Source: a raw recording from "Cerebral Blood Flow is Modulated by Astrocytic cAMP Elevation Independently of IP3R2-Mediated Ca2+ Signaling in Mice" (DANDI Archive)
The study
The authors ask whether a rise in astrocyte cAMP changes blood vessel diameter in mouse cortex, and whether this needs calcium release through the IP3 receptor type 2 (IP3R2). Astrocytes express bPAC, a bacterial enzyme that makes cAMP under blue light, delivered by AAV. IP3R2 knockouts are compared with wild-type mice.

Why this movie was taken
It is one of many recordings of astrocyte cAMP around a blue-light pulse. An awake female IP3R2-knockout mouse, about 15 weeks old, is imaged from above over somatosensory cortex with a one-photon macroscope. Pink Flamindo in astrocytes brightens as cAMP rises; vessels are dark and single cells are not resolved. Left: fluorescence, fixed contrast. Right: smoothed brightness change from the first 18 s (mid-grey none, white brighter, black dimmer; range ±12%). Blue light is on from 18.9 to 19.9 s; the even flash then is light leak. Blood volume, movement and bleaching also alter brightness; motion and bleaching are uncorrected. The clip covers 0 to 119.2 s, 0.8 s per frame (4 raw frames averaged), excerpted from a longer recording. Scale not recorded; the view may be rotated or mirrored.

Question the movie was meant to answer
Does the astrocyte cAMP signal change after the blue-light pulse in a mouse lacking IP3R2, and if so, when, where and for how long?

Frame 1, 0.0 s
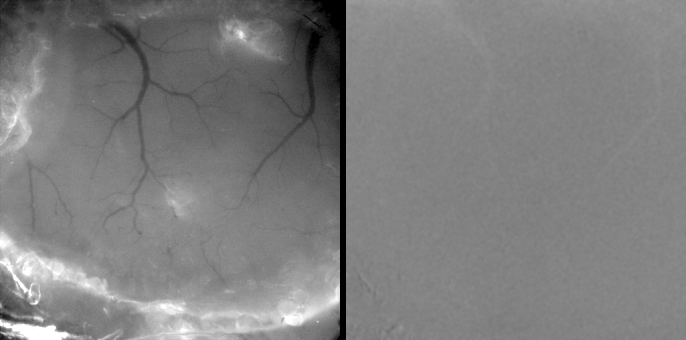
Astrocytes tile this cortex and wrap its vessels with endfeet, which places them to link signalling in the tissue to blood flow. Their cAMP level reflects a balance between synthesis by adenylyl cyclases and breakdown by phosphodiesterases, and it acts through effectors such as PKA and Epac. Here bPAC adds a light-driven cyclase that converts ATP to cAMP without needing a receptor, and Pink Flamindo reports the result. IP3R2 is the main known route for calcium release from astrocyte endoplasmic reticulum. Because bPAC acts upstream of or parallel to that store, its cAMP should not strictly require IP3R2, though calcium-sensitive cyclases and phosphodiesterases could shape the signal's size or duration.

The tissue is now at rest, before any blue light. Pink Flamindo gives a diffuse glow pooled from many astrocytes, crossed by two main branching surface vessels where haemoglobin absorbs light. The intense patches at the window margin and two within it may be dense expression, injection sites or autofluorescent tissue, so their brightness alone does not mean high cAMP. The change map is nearly uniform, so astrocyte cAMP sits close to its baseline average. The faintly brighter lines along the large vessels more likely reflect slightly less blood there, or small movement, than perivascular cAMP.

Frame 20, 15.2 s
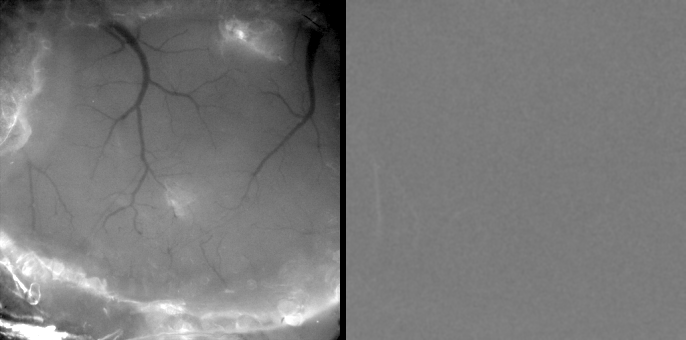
Astrocyte cAMP stays near baseline, while the pial vessels carry a small, shared fluctuation in blood content. Both large vessel trees darken at about 4.8 s, lighten at 8.0 to 10.4 s, darken again at 12.8 s and are back near neutral by 15.2 s. The sign changes along whole vessels, which fits lumens filling and emptying of haemoglobin better than a sideways shift, and it supports the earlier reading of the faint lines at 0 s. Slow vasomotion near 0.1 Hz is known in awake mouse cortex; arousal or body movement could also drive this, and too few cycles are seen to choose.

The tissue between the vessels brightens weakly and briefly at 8.0 s with the vessels, so reduced blood absorption, perhaps with slight brain movement, is likelier than cAMP synthesis. At 15.2 s a small lateral vessel lightens alone, so vessels are not always in step. A bPAC response must outlast and exceed these swings.

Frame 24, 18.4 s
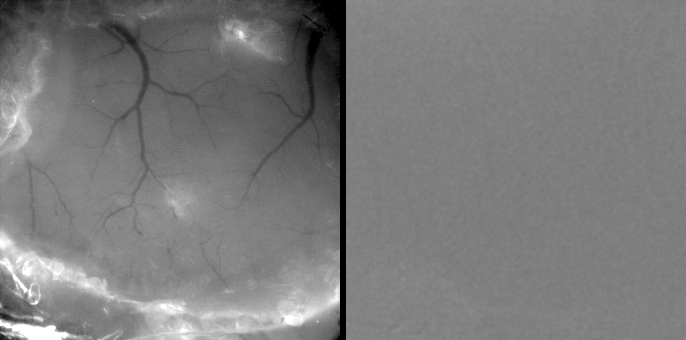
Astrocyte cAMP holds steady up to the last moment before the blue pulse, with synthesis and breakdown apparently balanced. Pink Flamindo between the vessels stays within frame-to-frame flicker of baseline. Because that baseline averages these same 18 s, a neutral map cannot give the absolute cAMP level. It does argue against a steady climb or marked bleaching, either of which would leave the end of the period offset from its mean.

bPAC is therefore producing no detectable new rise under the imaging light. Pink Flamindo is normally excited at longer wavelengths that bPAC's flavin absorbs poorly, although constant low cyclase activity would be hidden in the baseline.

The small lateral vessel returns to neutral by about 16.8 s, when a faint, brief lightening follows a distal part of the larger tree. By 18.4 s both are gone, so blood content is also near its average as the pulse approaches.

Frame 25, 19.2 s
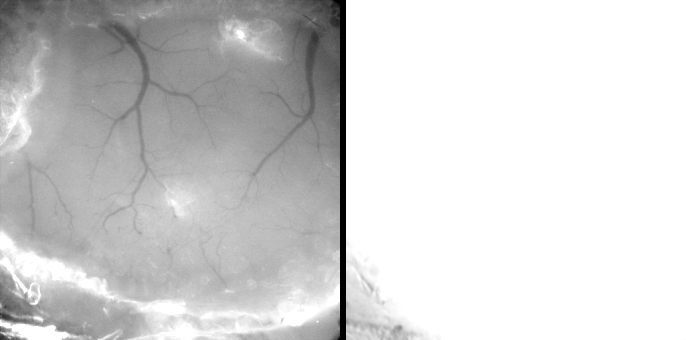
The blue pulse is now on, so bPAC in the astrocytes should be switching into its active state. In other work its flavin-binding BLUF domain responds to blue light within a fraction of a second and relaxes over roughly ten to twenty seconds in the dark. One second of light could therefore start cAMP synthesis that outlasts the pulse.

This frame cannot show whether that has happened. The whole cortex exceeds the +12% limit in one step, and the vessel lumens lift along with the tissue, as added stray light would do. Astrocyte cAMP would be expected to accumulate more gradually and to vary with bPAC expression. The weaker relative change in one corner beyond the bright window margin probably reflects uneven light or a different baseline there, not a cAMP boundary.

The large pial vessels keep their courses and show no obvious calibre change, though their contrast is reduced by the leak. The test is what signal remains once the light is off.

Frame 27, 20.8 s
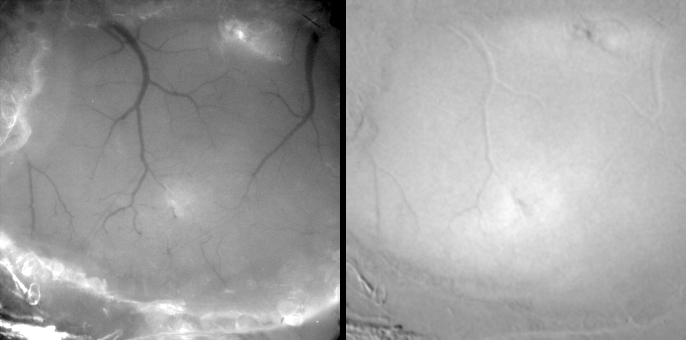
Astrocyte Pink Flamindo is already well above baseline within a second of the light going off, so most of the early cAMP rise was probably made during the pulse itself. The larger excess at 20.0 s is mainly residual blue light: the part lost by 20.8 s has the same spatial pattern as the leak at 19.2 s, at about a third of its strength, so it is not cAMP falling. At 20.8 s the gain is about 7% across most of the window, 9% around the inner bright patch and 2 to 3% beyond the bright margin. That pattern differs from the leak and probably reflects where sensor and bPAC are expressed.

Such speed is plausible, since cAMP-gated currents in bPAC neurons peak about 1.2 s after a brief flash [PMC8522238]. Pink Flamindo derives from mApple, and the mApple-based R-GECO1 photoactivates under blue light but relaxes with a half-life under 1 s [PMC3586699]. Pink Flamindo alone rose little under blue light in HeLa cells [PMC5544736]. Photoswitching could therefore add briefly here, and a signal that persists would favour cAMP.

The brain also shifts by about half a pixel at 20.0 s and is partly back by 20.8 s, perhaps a startle. The pale, paired edges of the large vessels come mostly from that, as vessel contrast itself is near its resting value.

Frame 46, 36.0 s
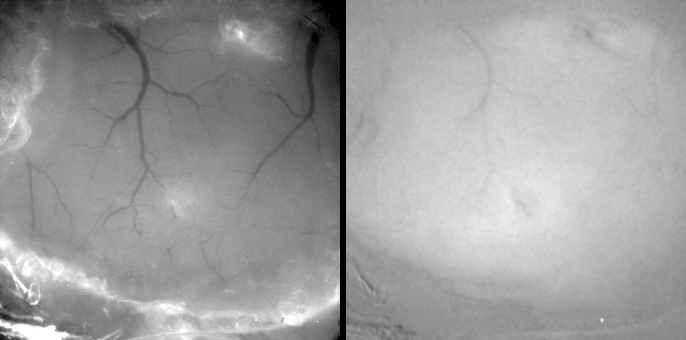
Astrocyte Pink Flamindo holds a nearly flat elevation for the 16 s since the pulse, which fits cAMP held up while bPAC slowly deactivates and phosphodiesterases work against it. From 21.6 to 36.0 s the tissue stays about 7 to 8% above baseline, and 9 to 10% around the inner patch, with neither a decay from 20.8 s nor a further build-up. Brief crests near 31 and 34 s reach only about 1% above the plateau and are no larger than the swings before the pulse. Photoactivation of an mApple-type sensor should have relaxed within a few seconds, so the lack of early decay makes cAMP the likelier cause, without IP3R2. A bPAC-free control is still needed. Tissue beyond the bright margin stays much nearer baseline, arguing against a lamp change.

Blood loss is also unlikely: vessel absorption rises from near rest at 22 to 23 s to about 11% above it at 25.6 s, then stays a little raised with swings. The 25.6 s darkening suggests extra filling after the movement at the pulse, or vasomotion. The fainter lines later may partly mean that lumens gain less signal than surrounding astrocytes.

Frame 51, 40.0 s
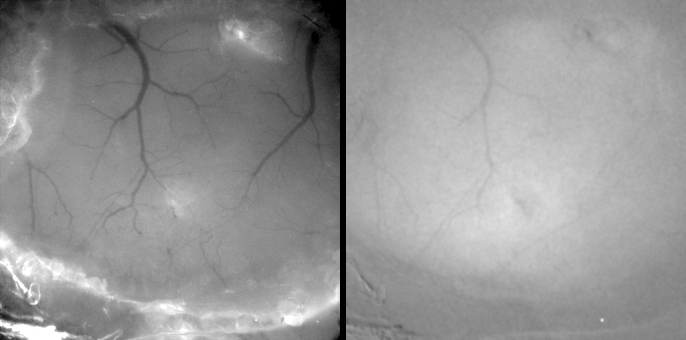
Astrocyte Pink Flamindo leaves its plateau, falling from about 7.6% above baseline at 36.8 s to 5.7% at 40.0 s, so phosphodiesterases may be starting to outpace a relaxing bPAC. The loss is shared across the window, from the larger tree's territory to the tissue near the bright lower margin. In absolute terms it is smaller but still present beyond that margin. More blood in capillaries and small vessels would absorb fluorescence and could account for part of it, so the start of cAMP decay cannot be fixed from these few seconds.

The pial vessels take on only a little more absorption, less than at 25.6 s. Distal branches of the larger tree and fine branches beyond it now stand out, which suggests slight filling of small vessels as well. The brain does not move sideways over this stretch, so blood is likelier than displacement, though no calibre change is evident.

The signal remains clearly above baseline 20 s after the pulse. Astrocyte cAMP might promote such filling, but similar swings occurred before the pulse, so vasomotion or arousal remains plausible.

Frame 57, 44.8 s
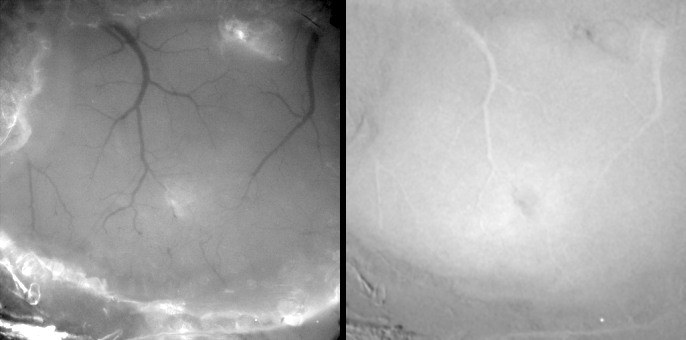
The pial vessels abruptly lose blood absorption, reversing the filling seen at 40.0 s. The larger tree stays dark through 43.2 s. The small lateral vessel starts to pale at about 43.2 s, the large trunk at 44.0 s, and by 44.8 s both trees are clearly paler than the surrounding tissue. Constriction or drainage, lowering haemoglobin in the lumens, probably explains this. Axial brain movement could also weaken vessel contrast, and no calibre change can be measured by eye.

Astrocyte Pink Flamindo sags further to about 43.2 s, then brightens across the window as the vessels pale. That timing fits tissue blood unmasking fluorescence better than a new burst of cAMP synthesis, and it supports reading much of the earlier dip as absorption. Beneath these swings the elevation persists 25 s after the pulse, still strongest near the bright lower margin.

Such a quick reversal argues against the filling being a sustained, cAMP-driven dilation; vasomotion or an arousal change fits better.

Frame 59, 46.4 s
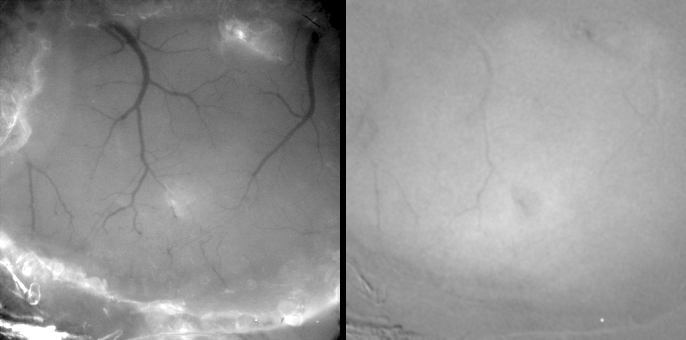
The pial vessels regain haemoglobin absorption almost at once, ending a pale phase that lasted only about 2 s. At 45.6 s the distal branches of the larger tree have already turned faintly dark, while its upper trunk keeps a pale strip beside a darker edge. By 46.4 s that tree and the small lateral vessel are faintly dark, and the second tree is near neutral.

Such a rapid swing, with paired edges along the trunk, makes brief brain movement likelier than the 44.8 s note allowed; a fast pressure or blood-volume change could accompany it. Slow vasomotion alone fits poorly.

Astrocyte Pink Flamindo loses its extra brightness across the window over the same frames. This supports movement or blood unmasking rather than a cAMP burst, which would have to be made and cleared within about two seconds. The remaining elevation, about 26 s after the pulse, is still strongest toward the bright lower margin, consistent with lingering cAMP, though photoswitching is not excluded.

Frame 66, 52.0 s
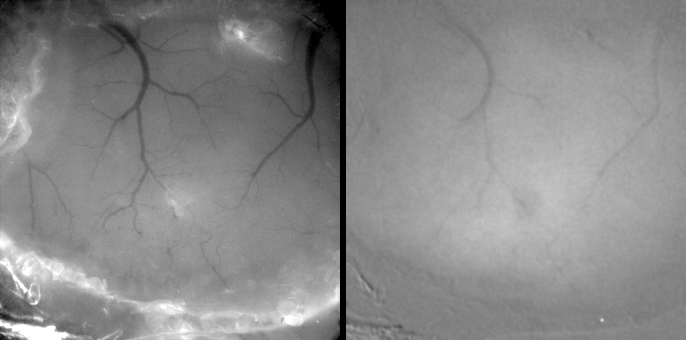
Astrocyte cAMP probably stays raised, though lower than before, while the pial vessels begin another filling phase. From 47.2 to 51.2 s Pink Flamindo runs near 5% above baseline, about a third below its level before 37 s, which fits bPAC relaxing and phosphodiesterases gaining ground. The larger tree's trunk darkens gradually from about 48.8 s, then more strongly through 51.2 and 52.0 s, with its upper side branches; the second tree joins at 52.0 s. More haemoglobin in these lumens is the likeliest cause. The small lateral vessel darkens at 51.2 s but fades by 52.0 s, so filling is not uniform. Vasomotion or arousal could drive it.

The tissue loses nearly 2% in the single step to 52.0 s, across the whole window and slightly more around the upper trunk. Added blood absorption, including in small vessels, explains a step this fast better than cAMP clearance. Near the lower margin the elevation persists 32 s after the pulse. The inner bright patch now gains slightly less than its surroundings, suggesting that autofluorescence or unresponsive sensor dilutes its relative change, or that cAMP falls faster there.

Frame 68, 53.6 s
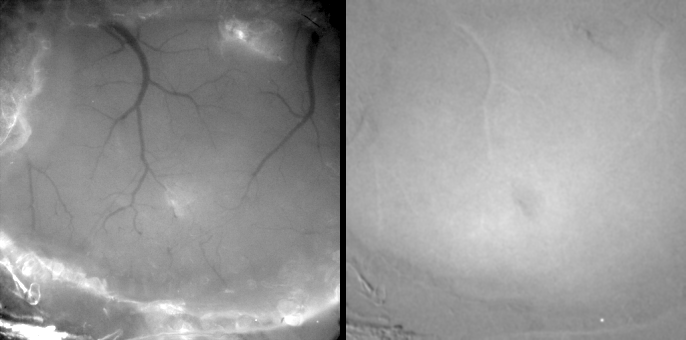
The pial vessels lose haemoglobin absorption quickly, ending the filling phase seen at 52.0 s. By 52.8 s the small lateral vessel is already pale and the larger trunk carries a pale strip while one side branch stays faintly dark; by 53.6 s both large trees are paler than the surrounding tissue. The sequence resembles that of 43 to 45 s, with rapid emptying and the lateral vessel leading. This time the brain does not shift sideways, so a real fall in blood content is the better reading; the edge beside the trunk was already there, from the small displacement left since the pulse. Two such events do not establish a rhythm, and arousal could also produce them.

Astrocyte Pink Flamindo brightens by about 2% across the window as the vessels pale, again best explained by blood unmasking fluorescence rather than new cAMP synthesis. The recovered level matches that before 52.0 s, so that dip was largely absorption, leaving a probable cAMP elevation 34 s after the pulse.

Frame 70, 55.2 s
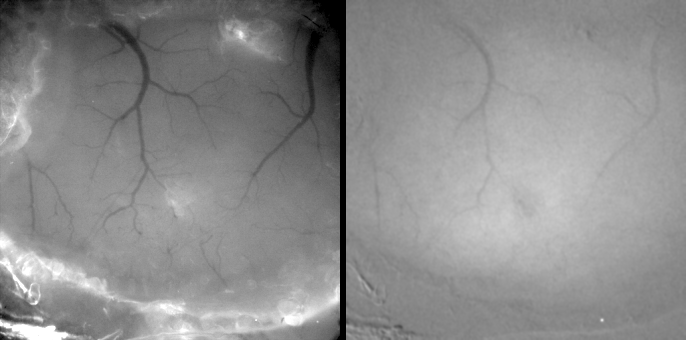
The pial vessels refill with haemoglobin within about 1.6 s, so the pale phase is again brief. At 54.4 s the larger tree is only partly reversed: its distal trunk is faintly dark, while pale strips persist along the mid-trunk and part of the small lateral vessel. By 55.2 s darkening runs along both large trees, the lateral vessel and fine side branches. Branches of many orientations darken together without sideways displacement, which fits added blood, although axial movement that sharpens vessel contrast could contribute.

A pale-to-dark reversal also followed 44.8 s, but that one came with a slight shift of the brain. The two need not share a cause, and vasomotion, arousal and movement all remain possible.

Astrocyte Pink Flamindo dims by more than 1% as the vessels fill, undoing much of its gain at 53.6 s, as blood absorption would predict. It remains elevated 35 s after the pulse, strongest near the lower margin, so a lingering cAMP rise remains likely.

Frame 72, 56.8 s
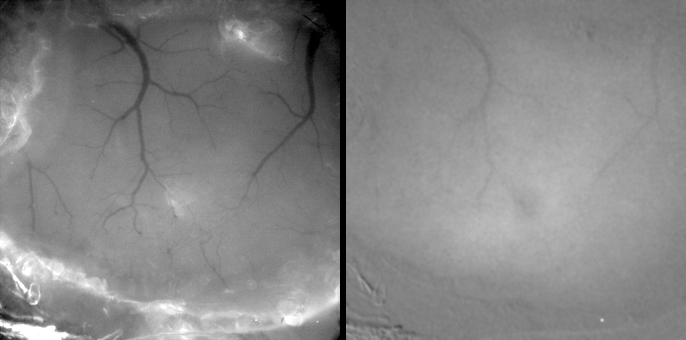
The astrocyte signal slips across the window while the pial vessels lose part of their added contrast, so tissue and vessels no longer change in opposite directions. The larger tree stays dark to its distal branches at 56.0 s, then both trees turn fainter by 56.8 s; the small lateral vessel fades first and is near neutral. Pink Flamindo dims modestly through both steps, including near the lower margin, rather than brightening as it did when these vessels paled before.

More blood in capillaries and small unresolved vessels, as surface lumens level off or begin to empty, could explain this; slight axial movement could also soften vessel contrast. Falling cAMP, as bPAC relaxes and phosphodiesterases act, may contribute, but a drop within 1.6 s is probably mostly haemodynamic or movement-related. It also shows that pial contrast alone cannot account for every tissue swing.

Pink Flamindo remains above baseline 37 s after the pulse, so a residual cAMP elevation is still likely.

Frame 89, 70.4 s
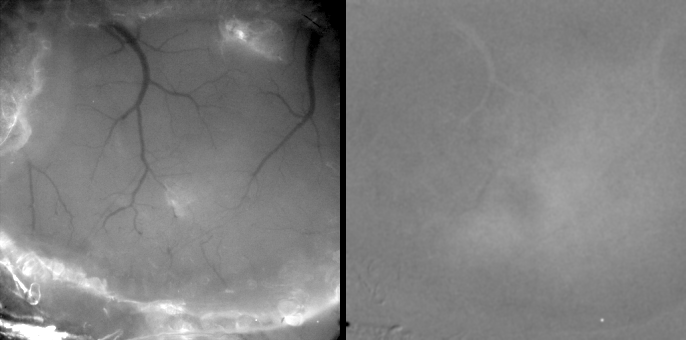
Astrocyte cAMP is probably being cleared steadily, with phosphodiesterases outpacing a bPAC that should by now be largely back in the dark state. Pink Flamindo falls from about 4% above baseline at 57.6 s, near half of its early plateau, to about 2.5% at 60.8 to 63.2 s. It lifts slightly at 64 s and continues to about 1% at 70.4 s. There is no sharp break near 64 s: the average slope before and after it is about the same, near 0.15% per second. The vessels, filled again at 59.2 s, fade toward neutral by 65.6 s without a matching recovery of the tissue, so surface blood explains the decline poorly. Sensor bleaching or more capillary blood could still contribute.

Around 68.0 s both trees and the lateral vessel turn clearly pale as the brain shifts briefly and then settles close to its original position. A body movement with some loss of surface blood is likely. The tissue barely brightens, unlike at 44.8 and 53.6 s, so any unmasking was offset.

The last step down at 70.4 s is quick enough to be partly haemodynamic. Tissue around the larger tree reaches baseline there, while a weak elevation persists around the inner bright patch and toward the second tree, about 50 s after the pulse.

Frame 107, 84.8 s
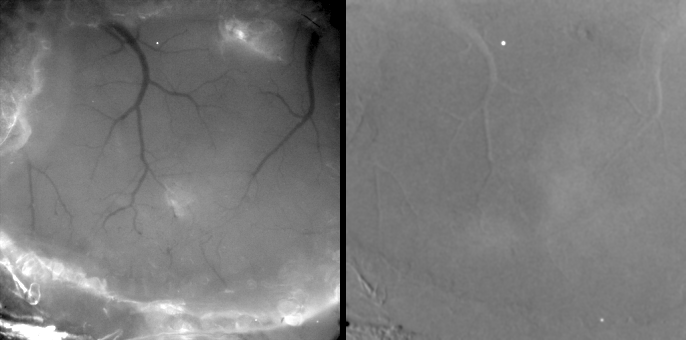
Astrocyte cAMP probably continues to fall toward its resting level, as the decline goes on at much the same average pace. Pink Flamindo is about 1.7% above baseline at 71.2 s and 0.7% at 76.8 s, by when the tissue around the larger tree is back at baseline. It stays weakly raised in the tissue flanking the inner bright patch and toward the second tree. A small lift at 80 to 82.4 s accompanies paler vessels, so unmasked fluorescence explains it better than new cAMP. By 84.8 s, 65 s after the pulse, only a faint remnant is left near the patch and second tree, and tissue around the larger tree is slightly below baseline. This fits phosphodiesterases clearing cAMP after bPAC relaxes, though bleaching would look similar. The earlier return around the larger tree could reflect a smaller initial rise, faster clearance or more blood there.

The pial vessels stay near neutral until about 77.6 s, then pale from about 79 s, with the lateral vessel and fine branches clearly pale by 84.8 s. Less surface blood should unmask fluorescence, yet the tissue dims after 83.2 s. Sharp paired edges at the window margin at 84.8 s point to brain movement, so that last step is not purely cAMP loss.

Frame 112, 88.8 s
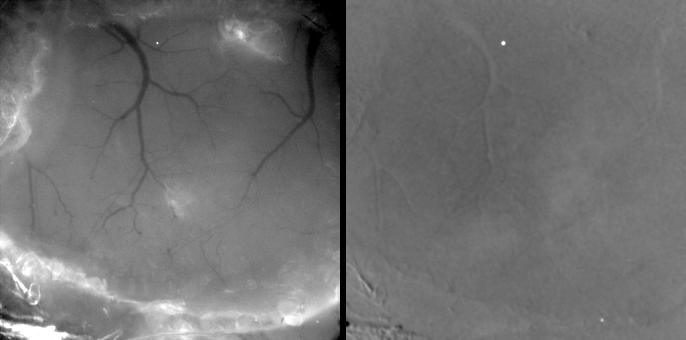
The pial vessels pass through a marked pale phase, probably with a body movement, and the tissue then darkens. From 85.6 s both large trees, the lateral vessel and fine branches turn pale together. Paired edges at the window margin and around the bright patches peak at 86.4 s, when the brain is displaced by nearly one pixel. The displacement eases by 88.0 s, but the vessels are still about as pale then, with both trees losing absorption along their length. A real loss of surface blood is therefore likely, beyond what displacement or defocus would give.

By 88.8 s the vessels are only faintly pale, but Pink Flamindo has dropped by nearly 3% across the window since 86.4 s, and lies well below baseline around the larger tree. About half of that drop comes within 0.8 s, too abruptly for phosphodiesterases to be the main cause. Extra blood in capillaries and small vessels after movement or arousal fits better, on top of slow cAMP decline or bleaching. Tissue beyond the bright margin also dims, by about 1%, so part of the change is not confined to the responding cortex.

Tissue near the inner patch and toward the second tree stays relatively brighter, but is itself slightly below baseline, so any cAMP elevation left 69 s after the pulse is small and uncertain.

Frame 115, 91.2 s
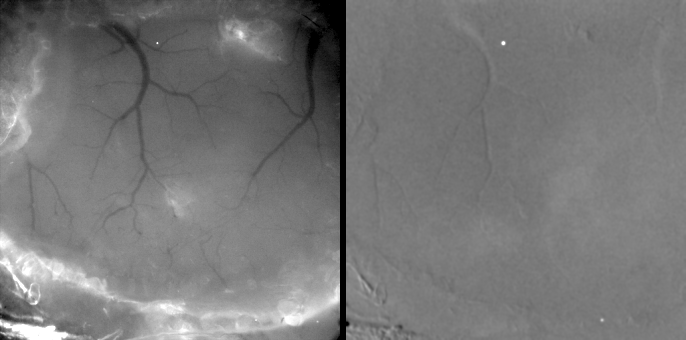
The small vessels of the cortex probably give up the extra blood they took on after the movement, so the astrocyte signal comes back toward baseline. Pink Flamindo is lowest around the larger tree at 89.6 s, while that tree and its side branches turn pale again. The tissue then brightens through 90.4 and 91.2 s, ending near or just below baseline. A dip that reverses within about 2 s supports the haemodynamic reading at 88.8 s, and that drop should not be counted as cAMP clearance; a fresh cAMP burst is not needed to explain the recovery.

The pial paling fades as the tissue recovers. By 91.2 s one side branch of the larger tree is faintly dark, while the trunk keeps a pale strip beside a dark edge, so some refilling is likely but a small residual displacement of the brain contributes.

Tissue between the inner patch and the second tree stays slightly brighter than its surroundings. Any cAMP elevation left there 71 s after the pulse is marginal, consistent with near-complete decay.

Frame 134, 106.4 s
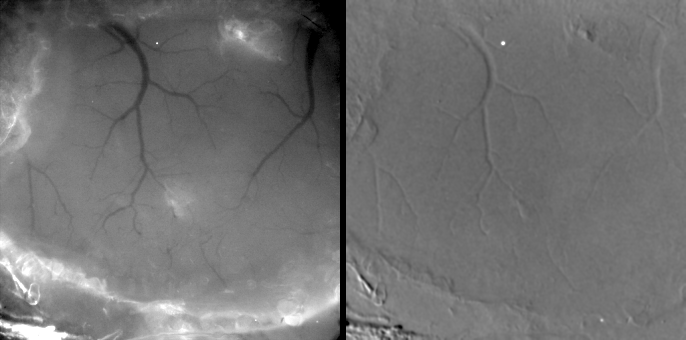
Astrocyte cAMP no longer shows a detectable elevation, and another movement-like event now dominates the signal. Through 96.0 s Pink Flamindo sits near or just below baseline, with a faint remnant between the inner patch and the second tree, 76 s after the pulse. By 99.2 s both large trees, the lateral vessel and fine branches are pale with sharp paired edges, as at 86.4 s. The brain has shifted by nearly a pixel, probably with less surface blood; brightening beside the upper second tree is too local and sudden for bPAC-made cAMP.

From 100.0 s the window dims to nearly 2% below baseline, lifts slightly at 104.0 s, then dims again by 106.4 s, when the remnant is barely distinguishable. Tissue beyond the bright margin dims less, arguing against lamp drift. The brain does not return but stays about half a pixel displaced, so paired edges persist even though vessel contrast is close to its resting value by 106.4 s. Extra small-vessel blood after movement probably contributes to the dimming. Bleaching or a cAMP undershoot is possible. With the baseline disturbed, the exact end of the cAMP rise cannot be timed.

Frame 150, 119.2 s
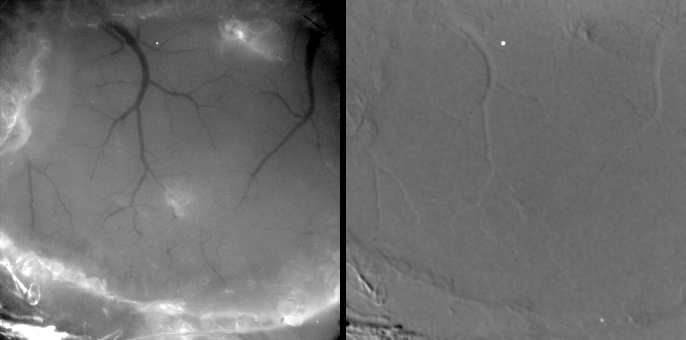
Astrocyte cAMP shows no renewed rise, and the cortex ends the clip without the spatial pattern the pulse left. Pink Flamindo stays about 2% below baseline, dipping further at 110 s, lifting at 112.8 to 113.6 s and at 116.8 s, and sinking again by 119.2 s. The whole window swings together within seconds, so small-vessel blood or movement fits better than cAMP turnover. Any remnant between the inner patch and the second tree is lost by the end. A slow loss of signal like the slight, uncertain downward drift before the pulse would be enough to give the persistent deficit, so bleaching is a likely part of it, with extra blood or a cAMP undershoot as alternatives. The pial vessels keep paired edges, as the brain is still about 0.4 pixel from its starting position.

Overall, the signal rose with the pulse, held a plateau of about 7 to 8% until about 37 s, then fell fairly steadily, passing half height near 58 s and reaching baseline near 86 s. This fits bPAC-made cAMP without IP3R2; a sensor-only control is not shown here. Apparent trunk width stayed within about 5% of its resting value, so no sustained dilation of the large vessels was resolved.

